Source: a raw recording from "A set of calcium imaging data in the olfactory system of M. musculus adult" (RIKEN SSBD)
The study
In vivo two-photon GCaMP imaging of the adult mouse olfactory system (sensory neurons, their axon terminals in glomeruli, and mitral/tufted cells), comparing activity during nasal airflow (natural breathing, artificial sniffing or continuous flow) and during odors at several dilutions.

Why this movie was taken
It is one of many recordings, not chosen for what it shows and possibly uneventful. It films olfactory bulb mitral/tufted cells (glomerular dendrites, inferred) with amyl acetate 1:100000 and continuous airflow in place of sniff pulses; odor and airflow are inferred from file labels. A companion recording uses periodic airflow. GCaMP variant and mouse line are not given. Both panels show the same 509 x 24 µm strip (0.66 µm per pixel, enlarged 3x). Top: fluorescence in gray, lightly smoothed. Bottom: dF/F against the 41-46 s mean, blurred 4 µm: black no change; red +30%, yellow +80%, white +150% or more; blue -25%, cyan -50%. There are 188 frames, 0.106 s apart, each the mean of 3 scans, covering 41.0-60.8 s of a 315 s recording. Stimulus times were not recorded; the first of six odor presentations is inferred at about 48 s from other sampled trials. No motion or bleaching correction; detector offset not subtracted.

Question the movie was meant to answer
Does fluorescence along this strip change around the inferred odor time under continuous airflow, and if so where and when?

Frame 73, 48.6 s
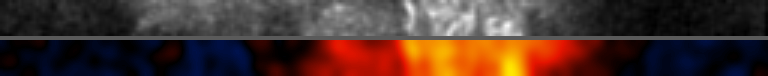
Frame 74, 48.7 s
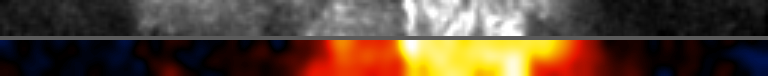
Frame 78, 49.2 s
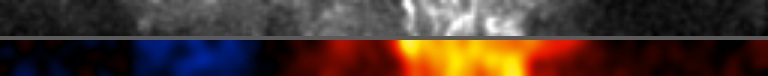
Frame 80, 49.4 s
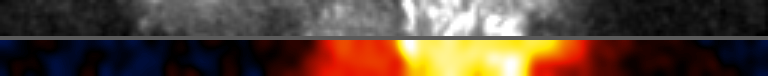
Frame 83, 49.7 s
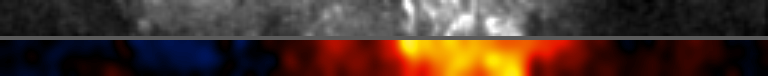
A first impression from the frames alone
Two calcium pulses about 0.6 s apart under nominally steady airflow, then no clear third. Frames: both patches rise at 48.6 s, crest near 48.8 s, trough near 49.2 s, crest again at 49.4-49.5 s to almost the same height, and reach baseline by about 50.0 s. Continuous airflow should remove sniff pacing, so paired crests in two fields need a common timer. Inference: pulsed odor delivery, residual breathing or a rhythm made within the bulb. The equal crests argue against strong adaptation between pulses. The abrupt end after two crests is unexplained.

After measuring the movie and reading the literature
Two smell responses, probably timed by the equipment
Under steady nasal airflow a patch of mouse smell-processing tissue brightened twice about 0.6 seconds apart, and because a recording with pulsed airflow shows a similar pair at nearly the same seconds, the timing probably comes from the equipment, although no record of smell delivery exists to prove it.

Tests that would settle the cause could not be run: there is no valve command, odor trace, breathing trace or blank trial, and only one of six presentations is available. What follows rests on one pair in one movie and one companion.

The pair is real. In the punctate glomerulus dF/F reaches 2.10 at 48.84 s, dips to 1.25 and returns to 1.98 at 49.43 s; the adjacent patch goes 0.83, 0.26, 0.77. The dips are 8-10 baseline SD, appear in 16 of 16 bins, survive removal of clipped pixels, and are not made by averaging three scans, since a simulated plateau gives one peak. The patch is not merely scattered light: a fixed share could supply at most about half its crest. Signal is at baseline by 50.1 s with no third pulse.

The timing is probably external. With periodic sniffs, the same glomerulus follows each clean-air sniff at 0.599 s, and its odor crests fall at 48.86 and 49.40 s. That is within 0.03 s of the main movie in the glomerulus and right flank, but 0.06-0.09 s off in the patch. In the main movie, rhythm at that period outside odor is only 0.004-0.017, against about 0.21, so airflow was steady as far as this airflow-sensitive glomerulus can tell. The simplest account is two odor puffs on the sniff clock in steady carrier air; the end after two crests is then the end of odor.

Several measurements weaken this. The first crests match because odor onset is fixed, so the evidence is mainly the interval: 0.588 s here, 0.543 s in the companion, 0.599 s for the clock. A random rhythm would match as well about one time in ten. Odor crests lead the clock by 0.07-0.13 s. Two of ten region-segments show a faint excess at 1.4-2.0 Hz after the odor (p=0.017 each, uncorrected), and a weak 1.34 s rhythm precedes it, perhaps breathing. A bulb-made oscillation triggered by odor onset would repeat in both recordings and is unlikely, not excluded. Flow pulses accompanying the valve may contribute.

The near-equal crests (mostly 0-18% decline) do not measure adaptation, because the concentration of each puff is unknown.

The nearest opened paper shows mouse mitral/tufted cells following odor pulses under nearly constant airflow, with odor measured (PMC9145232). Nothing of substance remains as new. The likely source (Iwata 2017, inferred) was not readable; a citing paper describes odor phase shifts lost without mechanical stimuli, consistent with this design. The first reader's 'pulsed odor delivery' is favoured over its other options. Interest is low.

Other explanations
Rhythm made in the bulb by odor onset, about 8%. For: it would also repeat at fixed latency in both films, so the companion does not exclude it. Against: its interval would have to equal the external sniff period and it stops after two near-equal cycles.
Residual breathing, about 5%. For: slow fits in the main glomerulus before odor beat a shuffle (1.34 s, R2 0.27 against shuffle maximum 0.22; right flank 1.36 s, 0.28 against 0.18), and the faint 1.4-2.0 Hz excess after odor. Against: no such excess before odor (p=0.12 glomerulus, 0.40 patch), and timing agrees with another recording. Free breathing would match by chance about 1 time in 10.
Valve-linked airflow pulses rather than odor as the drive, about 10%: still external. Against: clean sniffs give only 0.21 in the glomerulus and 0.04-0.06 in the patch, versus odor crests of 2.1 and 0.8. Blank-odor trial missing.
Mislabelled periodic airflow, about 2%: the clean-air rhythm is 12 times weaker or less in the main movie.
Motion, clipping, averaging, repeated frames: under 1%.
Light spread as the sole reason the patch follows the glomerulus: not supported; at most about half of its crest can be spread. This assumes a fixed share.

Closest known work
Nearest opened: PMC9145232. Mouse mitral/tufted cells follow odor pulses at 2-20 Hz with airflow kept nearly constant by a compensating valve, with blank trials. Same: output neurons follow external odor pulses under steady flow. Differs: electrophysiology, free breathing, rates above our 1.7 Hz, odor trace measured. Left as new: nothing of substance, only one calcium example at 1.7 Hz without an odor trace.
PMC6597857 (opened): calcium responses to artificial inhalation; differs, 0.25 Hz vacuum pulses during 20 s odor.
PMC7378796 (opened): sniff-locking visible with GCaMP6f; differs, breathing as timer.
PMC12506969 (opened) and PMC13116878 (opened): secondary accounts of Iwata 2017.
PMC8127944 (abstract only): mitral/tufted activity shaped by odor plumes. PMC3027679 (abstract only): rat bulb under simulated nasal airflow.

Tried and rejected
Clipping as cause of equal crests: rejected with non-clipped pixels, though these are the dimmer ones.
Repeated frames and movement: rejected. Scan averaging: rejected by simulation.
Steady 0.6 s rhythm in the main movie outside odor: amplitude 0.004 and 0.017, against 0.209 and 0.206 in the companion, where the same test finds it easily. The drift-tolerant band test is less clean: 2 of 10 region-segments exceed the null.
Light spread making the whole patch response: rejected as sole cause.
Lag between patch and glomerulus: -0.02 s, below one frame.
Third pulse in the main movie at about 50.0-50.1 s: none.
My first report's statements that the pairs agree within 0.03 s generally, and that breathing would not be expected to match, were too strong and are narrowed here.
First permutation script failed and was rerun.

